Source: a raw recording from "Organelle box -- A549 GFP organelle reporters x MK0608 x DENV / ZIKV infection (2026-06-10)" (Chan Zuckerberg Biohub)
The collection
Live A549 human lung adenocarcinoma cells, each well with one GFP organelle marker and one mCherry virus reporter, were filmed with or without dengue or Zika virus, and with MK-0608 (blocks viral genome replication) or its solvent DMSO, to follow organelles and infection together.

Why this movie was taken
It is one of 16 fields of the Zika plus DMSO condition with this marker; nobody chose it for what it shows. Other wells hold Zika plus MK-0608 (30 µM) and uninfected cells with either treatment. Top left: GFP-G3BP1, a stress granule marker (maximum projection, possibly not the full cell depth). Top right: label-free phase, one plane. Bottom left: mCherry pAL17, a Zika translocation sensor; from general knowledge, such sensors are anchored in the endoplasmic reticulum and move into the nucleus once cut by the viral protease. Bottom right: merge, GFP green, mCherry magenta. Spinning-disk confocal, 0.352 µm per pixel, gamma 0.7, fixed contrast; bright parts can saturate. Four frames, at 0, 6, 12 and 18 h; filming began a few hours after virus was added, dose not given. Cells can move, divide or detach unseen between frames. Bleaching, drift and focus are uncorrected.

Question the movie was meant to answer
Do the distributions of G3BP1 and of the sensor, and the cells' appearance, change over 18 h, and if so when and in which cells?

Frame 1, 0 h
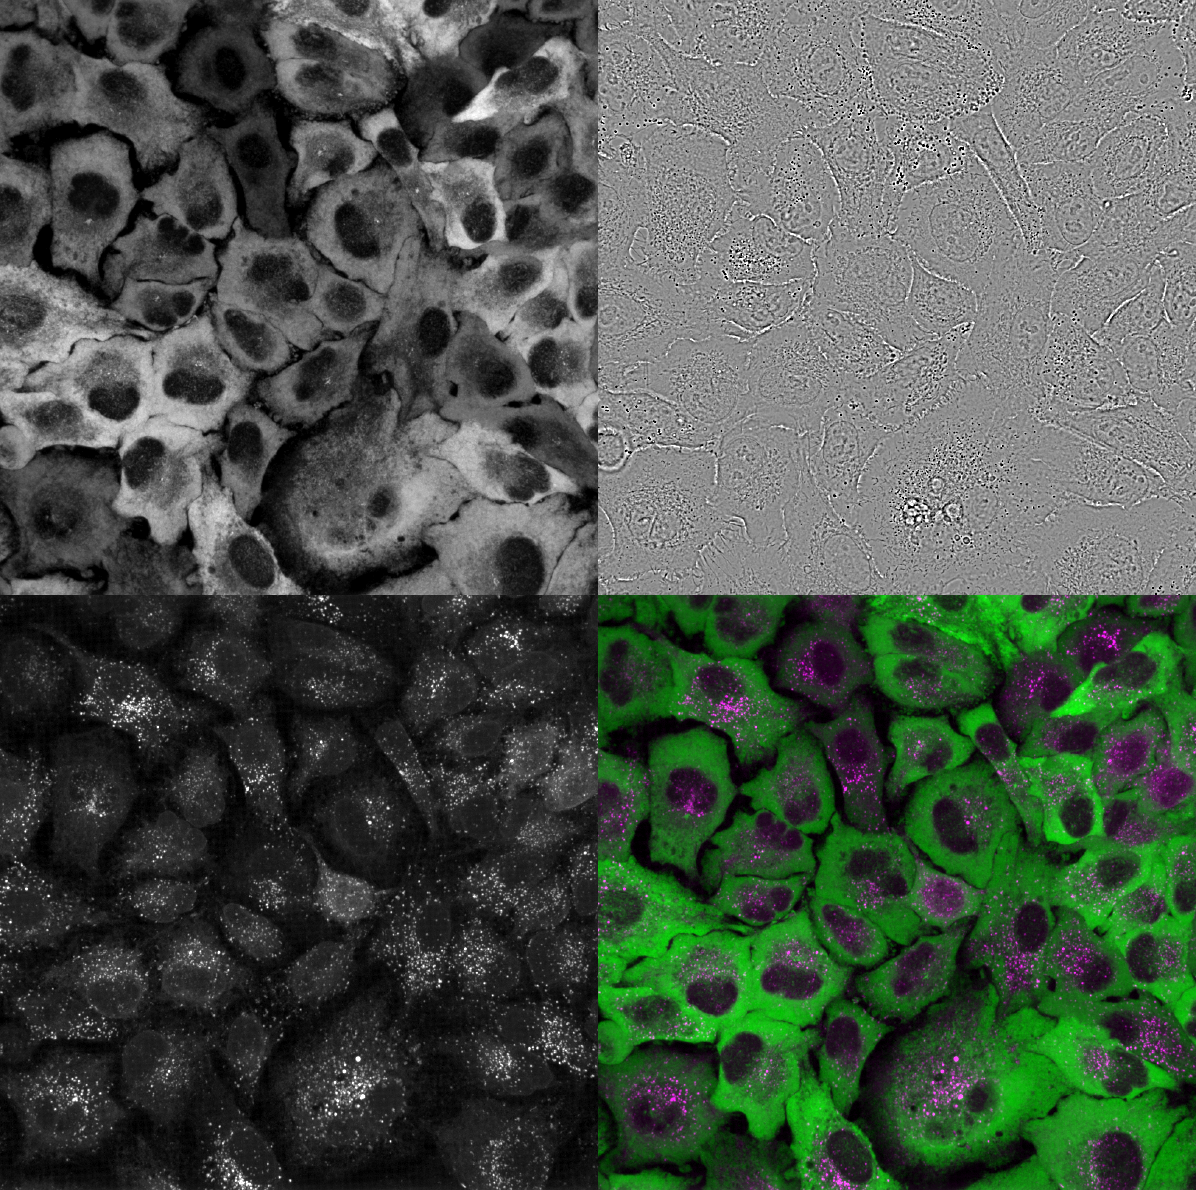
G3BP1 is an RNA-binding protein that normally stays dispersed in the cytoplasm. When stress halts translation and mRNA is released from ribosomes, it condenses with that RNA into stress granules. Zika virus tests this system because its RNA is translated and copied on endoplasmic reticulum membranes: double-stranded RNA can trigger PKR and shut down translation, yet in other studies Zika often restrains granule assembly (PMC6613768). The viral protease, made at the same membranes, should cut the sensor and let its mCherry part enter the nucleus. DMSO leaves replication unblocked, so the film can ask which cells reach that point and whether G3BP1 responds.

At this first time point the A549 cells show no widespread stress response. G3BP1 fills the cytoplasm smoothly and is largely kept out of nuclei, with only a few tiny perinuclear specks that uninfected wells share; its level varies from cell to cell, probably through unequal expression. The sensor forms a faint cytoplasmic haze that outlines the nuclear envelope in several cells, as an uncut ER-anchored protein should, plus bright perinuclear puncta. Uninfected cells have the same puncta, so they do not report infection; they may be lysosomes holding acid-resistant mCherry. Most nuclei lack strong sensor signal. A small central cell and a pair near the right edge are bright throughout, probably through high expression. Several nuclei are already indented or lobed, as in uninfected wells, so nuclear shape alone cannot mark infection. Nearly all cells are spread and attached, while one very large cell contains phase-visible vacuoles, so vacuolation alone cannot indicate infection either.

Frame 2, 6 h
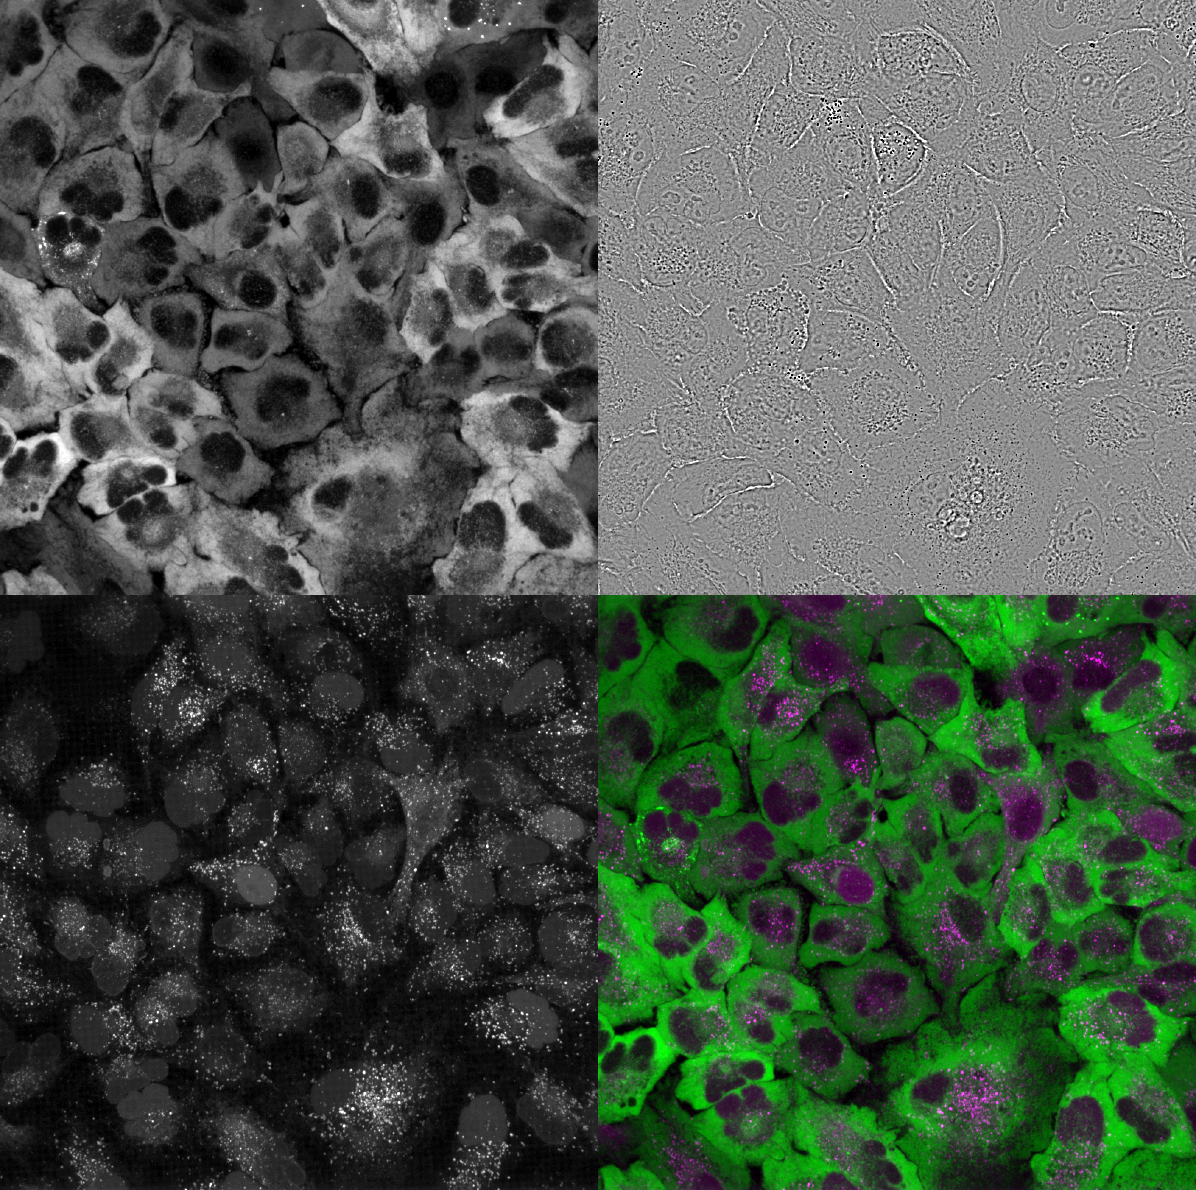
Viral protease has probably become active in much of the layer. Nuclei holding at least twice the sensor signal of their cytoplasm rise from about a quarter at 0 h to about six in ten, as expected once cleavage frees mCherry from the ER; uninfected fields stay near one in five. The puncta persist. Nuclear levels vary, suggesting cells are at different stages or express different amounts of sensor.

Many nuclei are kidney-shaped or lobed around a rounded juxtanuclear zone. In other studies, Zika gathers ER into a ring-shaped replication compartment beside the nucleus, with the centrosome at its core (PMC13517270), and that could deform the nuclei here. The evidence is weak at this stage, because uninfected wells of the same line also hold many indented and lobed nuclei, so the shape may belong to the cells rather than the virus.

G3BP1 nonetheless stays mostly diffuse. One cell near the left edge, with a lobed, sensor-positive nucleus, has many bright G3BP1 foci, probably stress granules; a cell at the upper edge has scattered foci, and another there shows a few. Protease activity thus appears to precede or occur without granule assembly in most cells, consistent with viral restraint but not proof of it. Cells remain spread, so infection has not yet caused widespread detachment.

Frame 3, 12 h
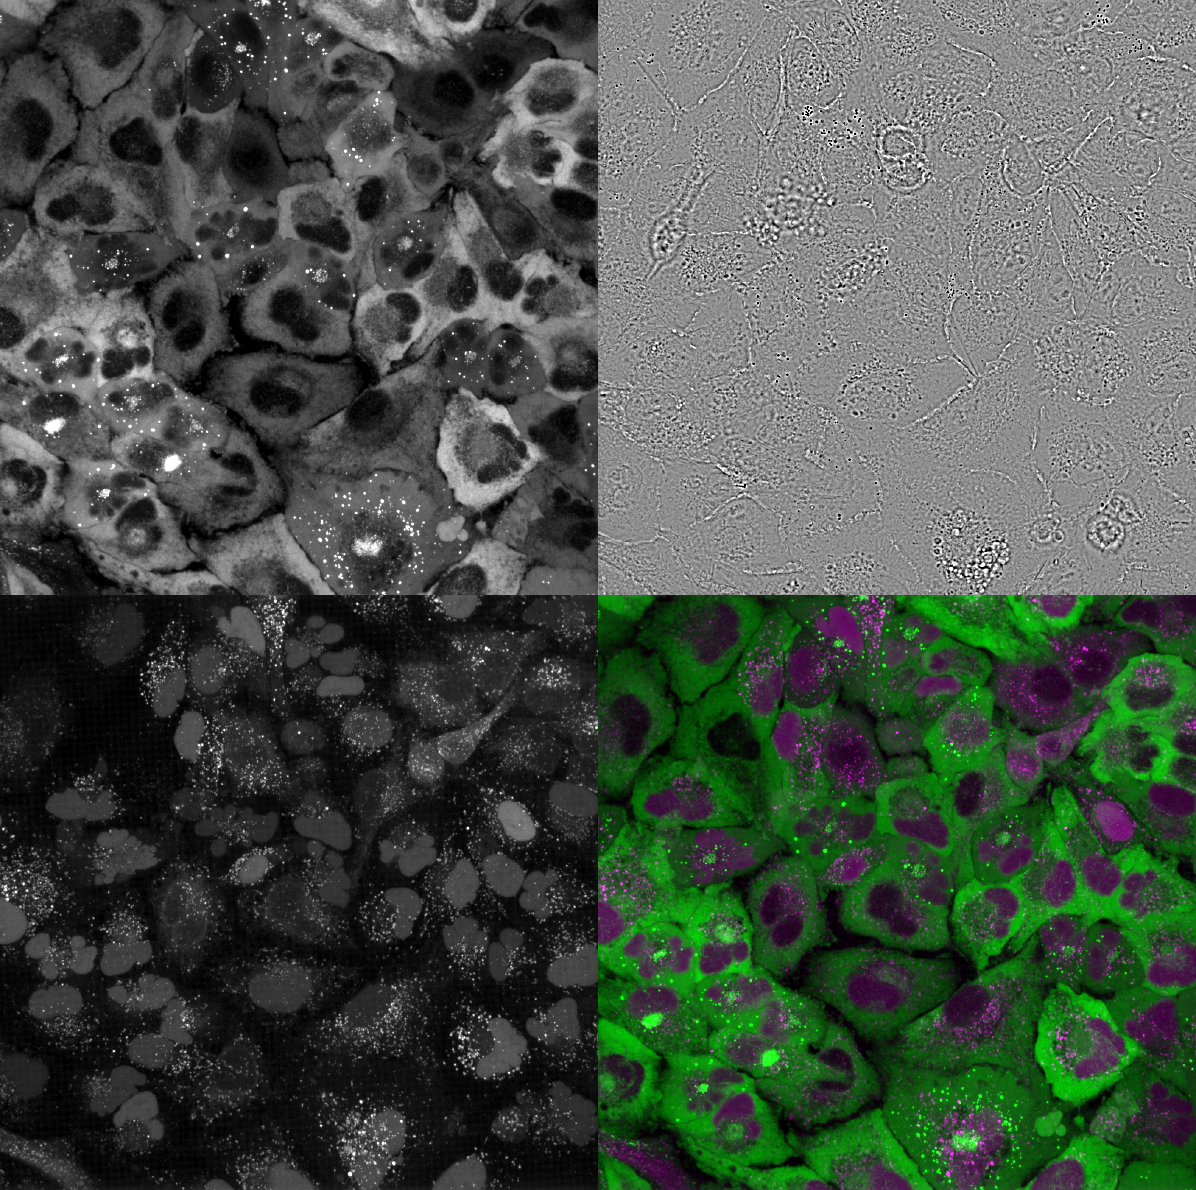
G3BP1 has now condensed in a sizeable minority, roughly 20 cells, so the restraint suggested at 6 h is incomplete or fails late. Affected cells carry scattered round foci, and often a tight cluster in the juxtanuclear hollow of a lobed nucleus. The scattered foci are probably stress granules formed after translation shuts down, through PKR sensing double-stranded RNA or PERK sensing ER stress. The central cluster may be G3BP1 held at the replication zone, as reported in Huh7 cells (PMC6613768), or granules gathered there; in A549 cells G3BP1 was not enriched at replication organelles (PMC10830107).

The cytoplasm between foci is smooth and often dim. Across the layer diffuse G3BP1 is about 14% lower than at 0 h, with little change in uninfected fields, so the loss is probably not bleaching; condensation draws some of it in, and reduced synthesis may add to it.

The sensor has meanwhile drained from the cytoplasm: its haze is down by more than a third since 0 h while it rises in uninfected cells, and over half the nuclei now hold more than three times their cytoplasmic signal. Many of these cells still have diffuse G3BP1, which supports cleavage preceding condensation.

The giant cell now has many foci, and its vacuoles have multiplied around the central cluster. G3BP1-filled blebs and a rounded, blebbing cell lie beside it, and raised or blebbing bodies also sit over the upper part of the layer. They suggest early deaths, though scattered rounded cells occur in uninfected wells too.

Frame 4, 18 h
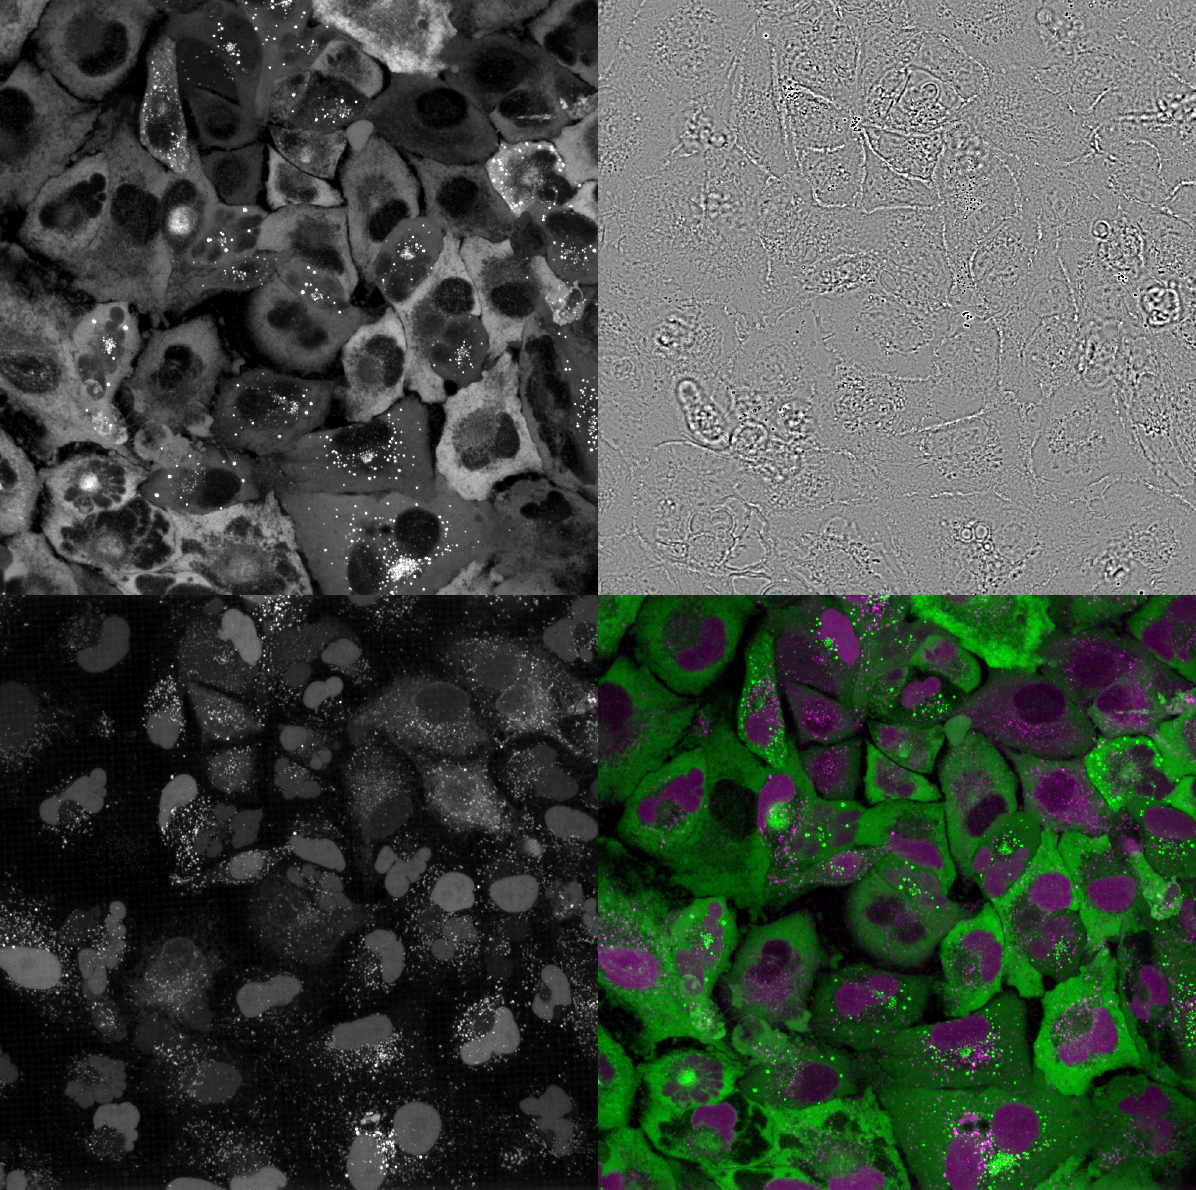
G3BP1 condensation spreads to new cells while some earlier responders are lost, so the number of cells with foci stays roughly level. Two broad, sensor-positive cells just above the giant cell, diffuse at 12 h, now carry scattered foci and a juxtanuclear cluster. Several central cells still hold theirs, suggesting sustained stress, although assembly and dissolution could cycle unseen between frames. The group to the left that was rich in foci has largely broken up; rounded, blebbing bodies and G3BP1-containing remnants lie there now, so some of these cells probably died, and other blebbing bodies have appeared near the right edge.

Condensation is not inevitable by 18 h: many cells with strong nuclear sensor and indented nuclei remain smooth, probably through viral restraint or later-stage stress. Cells lacking nuclear sensor also stay mostly diffuse. Sensor-positive nuclei are no more frequent than at 12 h, though the brightest are brighter. Diffuse G3BP1 keeps falling, to about 28% below 0 h, while uninfected fields lose 7% or less, as expected if infected cells make less protein.

At lower left, a cell's cytoplasm is crowded with large G3BP1-excluding spaces beyond its sensor-marked nucleus. They are also clear in phase, so they are probably vacuoles, and neighbours show similar spaces; ER-derived vacuolation accompanies Zika-induced death in other cells (PMC7508361). The giant cell, now showing two round sensor-positive nuclei, keeps its foci but has fewer vacuoles in this phase plane, so the two need not progress together.

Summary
Zika virus translates and copies its RNA on endoplasmic reticulum membranes. There its protease should release the sensor's mCherry into the nucleus, while double-stranded RNA and ER stress can halt translation and make G3BP1 condense with freed mRNA. At 0 h, G3BP1 was almost entirely diffuse, and the sensor lay in perinuclear puncta, a faint haze and nuclear-envelope outlines, with little in most nuclei. By 6 h, about six in ten nuclei held sensor, yet only a few cells had clear G3BP1 foci. By 12 h, roughly 20 cells had scattered foci, often with a juxtanuclear cluster, the sensor haze had drained from the cytoplasm, and blebbing cells appeared. By 18 h, new cells had condensed G3BP1 and blebbing remnants lay where a foci-rich group had been, so the number of responders barely changed; diffuse G3BP1 had fallen by about 28%. Many sensor-positive cells still kept G3BP1 diffuse. The layer thus probably passes from protease activity to a delayed, uneven stress response, with some death. Many nuclei were lobed around a juxtanuclear zone, but lobed nuclei also occur at 0 h and in uninfected cells.

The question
Largely answered for this field. All three readouts change. Sensor enters many nuclei between 0 and 6 h, contrasts most with the cytoplasm at 12 h, then levels off. G3BP1 condenses in very few cells by 6 h, then in a sizeable minority at 12 and 18 h, mostly cells with sensor-positive, often lobed nuclei. Blebbing appears at 12 h and expands by 18 h, when large vacuole-like spaces also appear. A second field of the same well shows the same course. Two uninfected fields with DMSO show neither G3BP1 foci beyond tiny specks nor a rise in strongly sensor-positive nuclei, so both changes go with infection. Two fields with MK-0608 also lack a foci response to 18 h, and their nuclear sensor rises later or less, which links both changes to genome replication; each condition is one well. Six-hour gaps prevent exact timing and secure tracking of most cells, and foci could form and dissolve unseen. Foci were not confirmed as stress granules.

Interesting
1. G3BP1 often clusters inside the hollow of a lobed nucleus; at 18 h one lower-left nucleus forms a rosette around it. Zika's ring-shaped replication compartment has the centrosome at its core (PMC13517270), so capture at replication sites and gathering at the microtubule centre look alike here. Other work disagrees on whether G3BP1 joins replication sites (PMC6613768, yes; PMC10830107, no). The pattern is clear, its cause unknown. Stain double-stranded RNA, NS3, TIA1 and γ-tubulin; depolymerise microtubules.

2. Sensor-positive cells respond differently, and G3BP1 level alone does not explain it: a bright cell beside the giant cell stays smooth at 12 and 18 h, while dimmer neighbours have foci. Granules were reported in about 10% of Zika-infected A549 cells at 24 h (PMC10830107); the larger share here may reflect added GFP-G3BP1, though uninfected cells expressing it form none. Viral load or PKR/PERK signalling may set the threshold. Moderately sure of the pattern; dimness may partly result from condensation and reduced synthesis. Film faster, then stain the same cells for phospho-eIF2α and viral RNA; inhibit PKR or PERK.

3. Large G3BP1-excluding spaces fill a lower-left cell at 18 h, and probably its neighbours, while much of their remaining G3BP1 is diffuse. Vacuolation may proceed without granules. Tentative, from a few cells at one time. Image an ER-membrane marker with G3BP1, and use electron microscopy.

